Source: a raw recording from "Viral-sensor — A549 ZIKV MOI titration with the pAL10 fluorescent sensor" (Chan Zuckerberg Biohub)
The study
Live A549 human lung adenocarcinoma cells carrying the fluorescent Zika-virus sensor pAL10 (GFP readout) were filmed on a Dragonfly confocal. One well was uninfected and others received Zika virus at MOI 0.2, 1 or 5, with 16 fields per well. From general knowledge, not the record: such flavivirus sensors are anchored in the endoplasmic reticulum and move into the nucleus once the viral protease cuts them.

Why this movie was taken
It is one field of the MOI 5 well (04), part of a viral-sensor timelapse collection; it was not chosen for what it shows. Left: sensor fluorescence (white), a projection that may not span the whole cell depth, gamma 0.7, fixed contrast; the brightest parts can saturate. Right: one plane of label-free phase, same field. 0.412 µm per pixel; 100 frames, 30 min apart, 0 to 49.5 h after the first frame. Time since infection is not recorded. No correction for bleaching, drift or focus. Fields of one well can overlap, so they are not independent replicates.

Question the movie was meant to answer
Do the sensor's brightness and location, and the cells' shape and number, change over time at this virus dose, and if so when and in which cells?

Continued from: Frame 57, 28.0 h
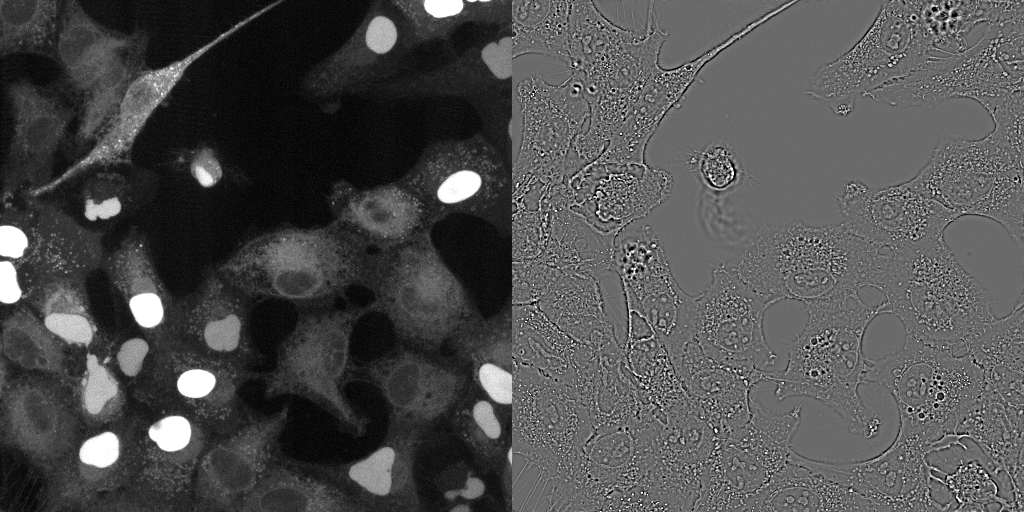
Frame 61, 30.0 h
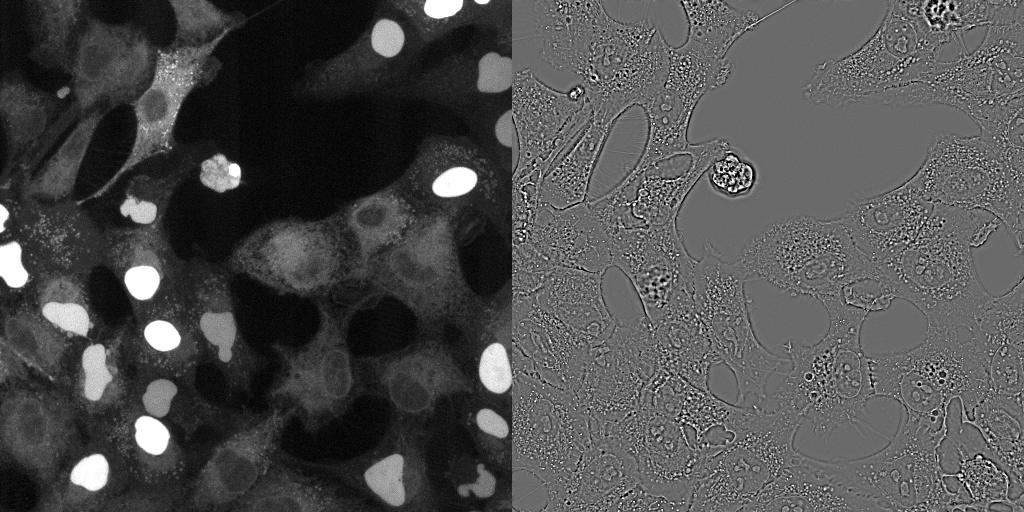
Protease-positive cells take different paths here: one breaks up while others stay attached and deform. The isolated gap cell, a ball at 28.0 h, bursts into a cluster of blebs by 28.5 h and stays a knobbly mass with one saturated body to 30.0 h. Many blebs still hold GFP, so membranes probably stay sealed; apoptotic-type death now fits better than leakage. With it, both daughters of the brightest cell have broken up, about 12 and 17 h after their birth at 11.5 h.

A lower-centre cell's moderately bright nucleus extrudes a knob by 29.0 h that lengthens into a finger by 30.0 h. GFP remains inside, so the nucleus is probably being squeezed or pulled without obvious rupture. The two lower-left sister nuclei keep their strand, with small GFP-filled bodies nearby that may be micronuclei, supporting a failed chromosome separation. Between them and the finger-bearing cell, two positive cells exchange positions, so they remain motile.

The bright uncut cell shortens and broadens, opening a gap beside its neighbours, and its nucleus stays dimmer. The central group, too, shows no clear cleavage.

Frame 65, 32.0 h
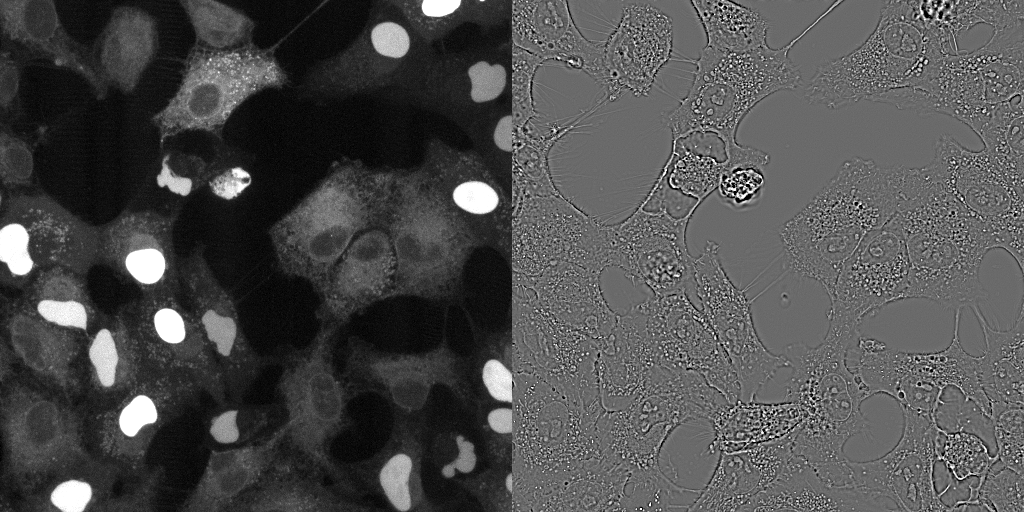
Loss of adhesion, more than new protease release, dominates this interval. The dim left-hand cells pull apart: one withdraws toward the left edge, stretching its link to a neighbour into thin strands, and by 32.0 h that neighbour has contracted into a granular oval on retraction fibres. Both of these uncut cells and the bright uncut cell are retracting, so this need not be virus damage; the bright cell's trailing tail shortens as it broadens, its nucleus still dimmer.

The dying gap cell condenses. Its GFP-filled blebs merge into a smaller, brighter mass with a dark cavity by 31.0 h, consistent with apoptotic shrinkage. Beside it, a positive cell's nucleus bends around a growing dark space, probably a swelling vacuole.

One lower-centre positive cell slides rightward and contracts into a granular strip, its nucleus still GFP-filled at one end. Nearby, the nuclear finger broadens back into the main body, which fits reversible squeezing. The central group swaps positions and compacts, nuclei still rimmed.

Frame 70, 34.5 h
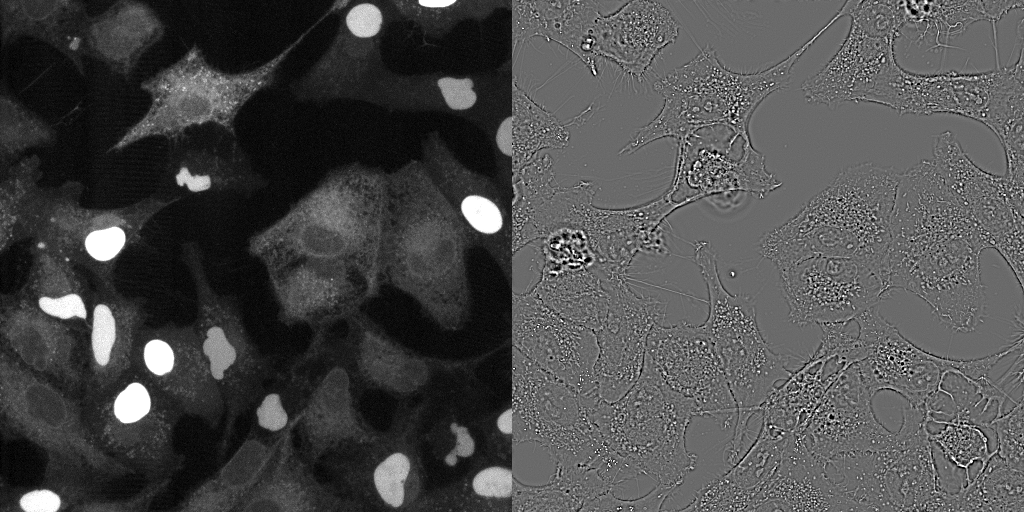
A protease-positive cell at the left edge dies within about an hour. It is spread with a saturated nucleus at 32.0 h; by 32.5 h it has contracted on retraction fibres, with dimmer, patchy GFP spread through its body. By 33.0 h it has broken into fragments and a few bright spheres. Nuclear envelope breakdown, either in death or in a failed mitosis, could release the GFP before fragmentation, and the breakup makes simple lifting out of depth a poor explanation. The debris gathers into a granular clump by 34.0 h as its positive neighbour spreads toward it; engulfment is possible but not shown.

The older gap corpse loses almost all GFP by 33.0 h while its phase body persists, then blurs. Late membrane leakage is likely, though lifting may contribute.

Other positive cells survive: the contracted lower-centre cell respreads, and the formerly fingered nucleus becomes scalloped yet keeps its GFP. The bright uncut cell elongates and the central group crawls, their nuclei still not outshining the cytoplasm.

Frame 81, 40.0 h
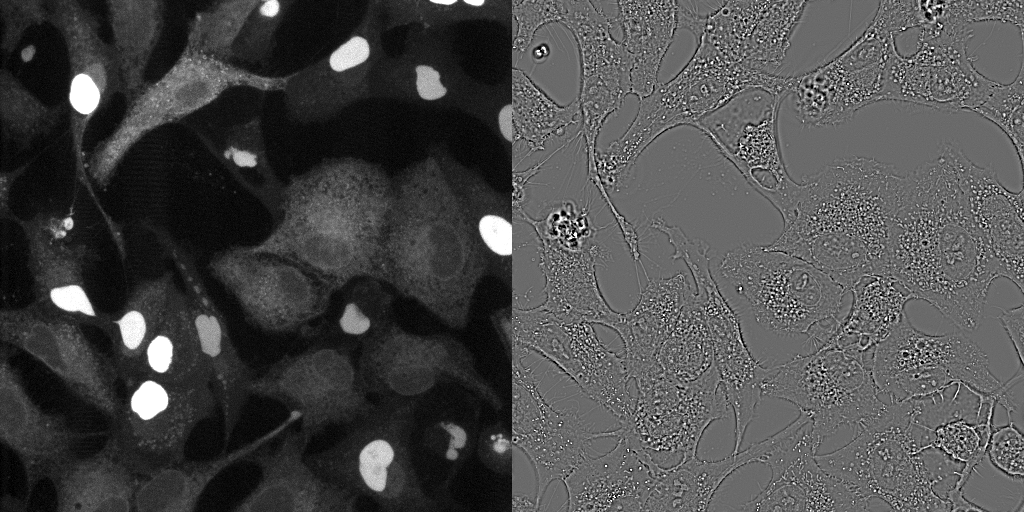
Protease-positive cells remain capable of long migration here. The left-edge positive cell that had spread toward the debris begins moving away by about 36.5 h, drawing out a long, thin tail by 39.0–40.0 h, while its saturated nucleus stays smooth. The GFP-filled spheres stay behind, so this cell did not take up the whole corpse. A dimmer body travels beside its nucleus; crowded ER membranes or a second nucleus could explain it.

The two lower-left sister nuclei taper toward each other along their strand, as if pulled through a persistent chromatin bridge more than 14 h after their division. The scalloped nucleus becomes smoother, while a lower-centre positive cell crawls up beneath the central group.

At the lower-right edge, another positive cell loses its bright nucleus between 35.5 and 36.5 h, leaving small bright fragments and a granular, rounded body; death is likely. The vacuolated left-hand cell beside the gap survives with a misshapen nucleus. The central group and the bright uncut cell still show no clear cleavage, suggesting uninfected cells, very late infection or poor reporting.

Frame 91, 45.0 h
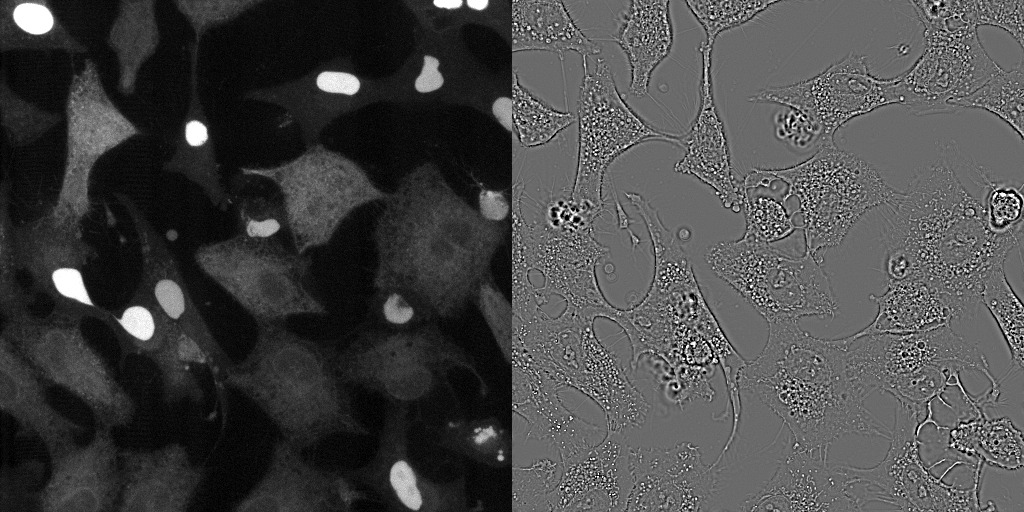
Three protease-positive cells die within about four hours, making this the heaviest loss so far. In the lower-left cluster, one cell's saturated nucleus shrinks by 41.0 h as GFP-filled blebs gather around it; by 42.5 h only fading fragments remain. Its lower neighbour keeps a bright nucleus until 43.5 h, when it is small and angular, then breaks up by 44.0 h. The third is the right-hand gap cell, now at the right edge: GFP dims and spreads through its body by 41.0 h, before blebbing by 41.5 h, some 27 h after its nucleus first outshone its cytoplasm. Apoptotic-type death fits these breakups, though the pathway is untested. The adjacent deaths could reflect similar infection timing or local signals.

The strand-linked sisters survive nearby. The left-edge migrant sheds part of its tail and moves on, while another positive cell crawls down into the gap. The vacuolated left-hand cell's nucleus bends around growing dark spaces, and a lower-centre nucleus gains a notch, probably from similar pressure.

The bright uncut cell breaks its long tether and the central cell contracts, but neither shows clear cleavage, so retraction alone is not a marker of infection.

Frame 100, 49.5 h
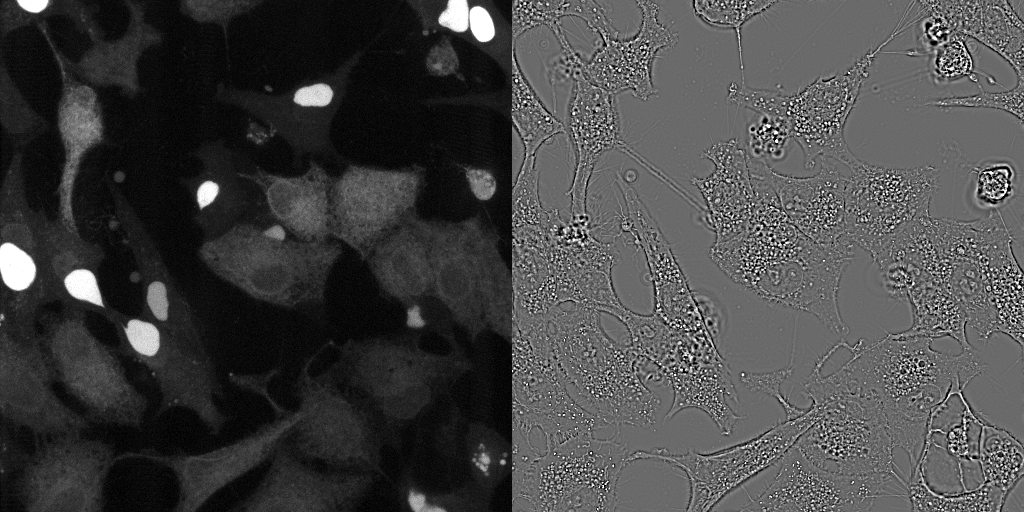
Sensor-uncut cells keep dividing beside protease-positive cells that die, so outcomes in this field still differ from cell to cell at the end. A contracted cell in the central group splits into two round daughters by 46.0 h, so its retraction, noted at 45.0 h, probably led into mitosis. A flat right-hand cell rounds by 46.5 h and separates by 47.0 h. All four daughters respread with rimmed, dimmer nuclei, giving no clear sign of cleavage.

In the upper-right positive cell, nuclear GFP dims by 46.5 h and fills a rounded body by 47.0 h. By 48.0 h that body is shrunken and granular. Nuclear envelope breakdown during death or a failed mitosis would fit.

The strand-linked pair survives, and the gap migrant drops its upper tether and joins the central group with a saturated nucleus. The vacuolated gap cell and the notched lower-centre cell show only small nuclear remnants; squeezing, loss of imaged depth or early death could each explain this.

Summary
These A549 cells hold an ER-anchored sensor that Zika protease should release, letting GFP enter the nucleus. At 0 h the sensor marks ER and nuclear rims, and most nuclei are dimmer than the cytoplasm. For about 12 h the cells mainly crawl, exchange contacts and divide; the central cell divides at 8.0–8.5 h and the brightest at 11–11.5 h. The first convincing release comes at 13–14.5 h: in the clearest cell, nuclear signal rises from 0.8 to 1.75 times the surrounding cytoplasm between 12.0 and 14.5 h while other nuclei stay dark and rimmed. By 16.5–22.5 h several positive nuclei saturate as their cytoplasm becomes dim and punctate, consistent with continuing cleavage.

Fates then diverge. Positive cells keep migrating, and two divide at 24–25.5 h. Others vacuolate, their nuclei bending around dark spaces. The brightest cell's two daughters break up, one at 22.5–24 h and the other from 28 h; further deaths follow, with three at 41–44 h. Contraction alone predicts little: the right-hand gap cell contracted at 20.5 h, recovered, and broke up only at 41 h. At 49.5 h, surviving positive cells, debris and sensor-uncut cells share the field.

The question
Largely answered for this field. Sensor brightness and location change clearly, cell by cell: ER pattern at 0 h, nuclear GFP in some cells by 14.5 h, saturated nuclei at 22.5 and 32.0 h. Most of the central group keeps dimmer, rimmed nuclei. In the sampled frames of two uninfected fields no nucleus filled with GFP, while their cells gained puncta, rounded and divided, so nuclear filling, but not puncta or rounding, tracks infection. Another MOI 5 field of this well shows bright nuclei by 13.5 h; one MOI 0.2 field shows only a few, from about 34.5 h. One field is too little for a dose curve.

Shape changes include vacuolation, nuclear deformation and fragmentation, mostly hours after release. Cells covered about 62% of the field at 0 h, 87% at 31.5 h and 81% at the end, whereas the uninfected fields kept filling or held their gain (28 to 61% and 40 to 99%). That fits loss of cells, but net number is unresolved because cells divide, overlap and cross the edges. Saturation hides late increases, and no viral stain shows which uncut cells are infected.

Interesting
1. Two protease-positive cells divided at 24–25.5 h, and both pairs of daughters had bright nuclei. Release need not block mitosis, so infection could pass to daughters. One pair stayed joined by a thin GFP-filled strand to 49.5 h, as if chromatin failed to separate. Zika causes mitotic abnormalities in neural progenitors (PMC5180086), but A549 cells may form bridges anyway. I am confident of the divisions and strand, less of the cause. A chromatin marker, NS3 staining and bridge counts in uninfected cells would test it.

2. Some cells stayed sensor-uncut beside positive ones to 49.5 h, and several divided late. They may have escaped infection, responded to interferon, which strongly restricts Zika in A549 cells (PMC7290589), or reported poorly. The pattern is clear, the cause unknown. Endpoint viral staining, interferon-pathway inhibition and a protease inhibitor control would separate these.

3. In three positive cells (about 32.5, 41 and 46.5–47 h), GFP dimmed and spread through a contracted body before blebbing, fragmentation or shrinkage. The two cells that divided at 24–25.5 h dispersed GFP too, so the dying cells may have been attempting mitosis, or nuclear breakdown may come early in death. Confidence is moderate for the sequence, low for the mechanism. Chromatin, nuclear-envelope and caspase reporters, imaged faster through full depth, would distinguish them.

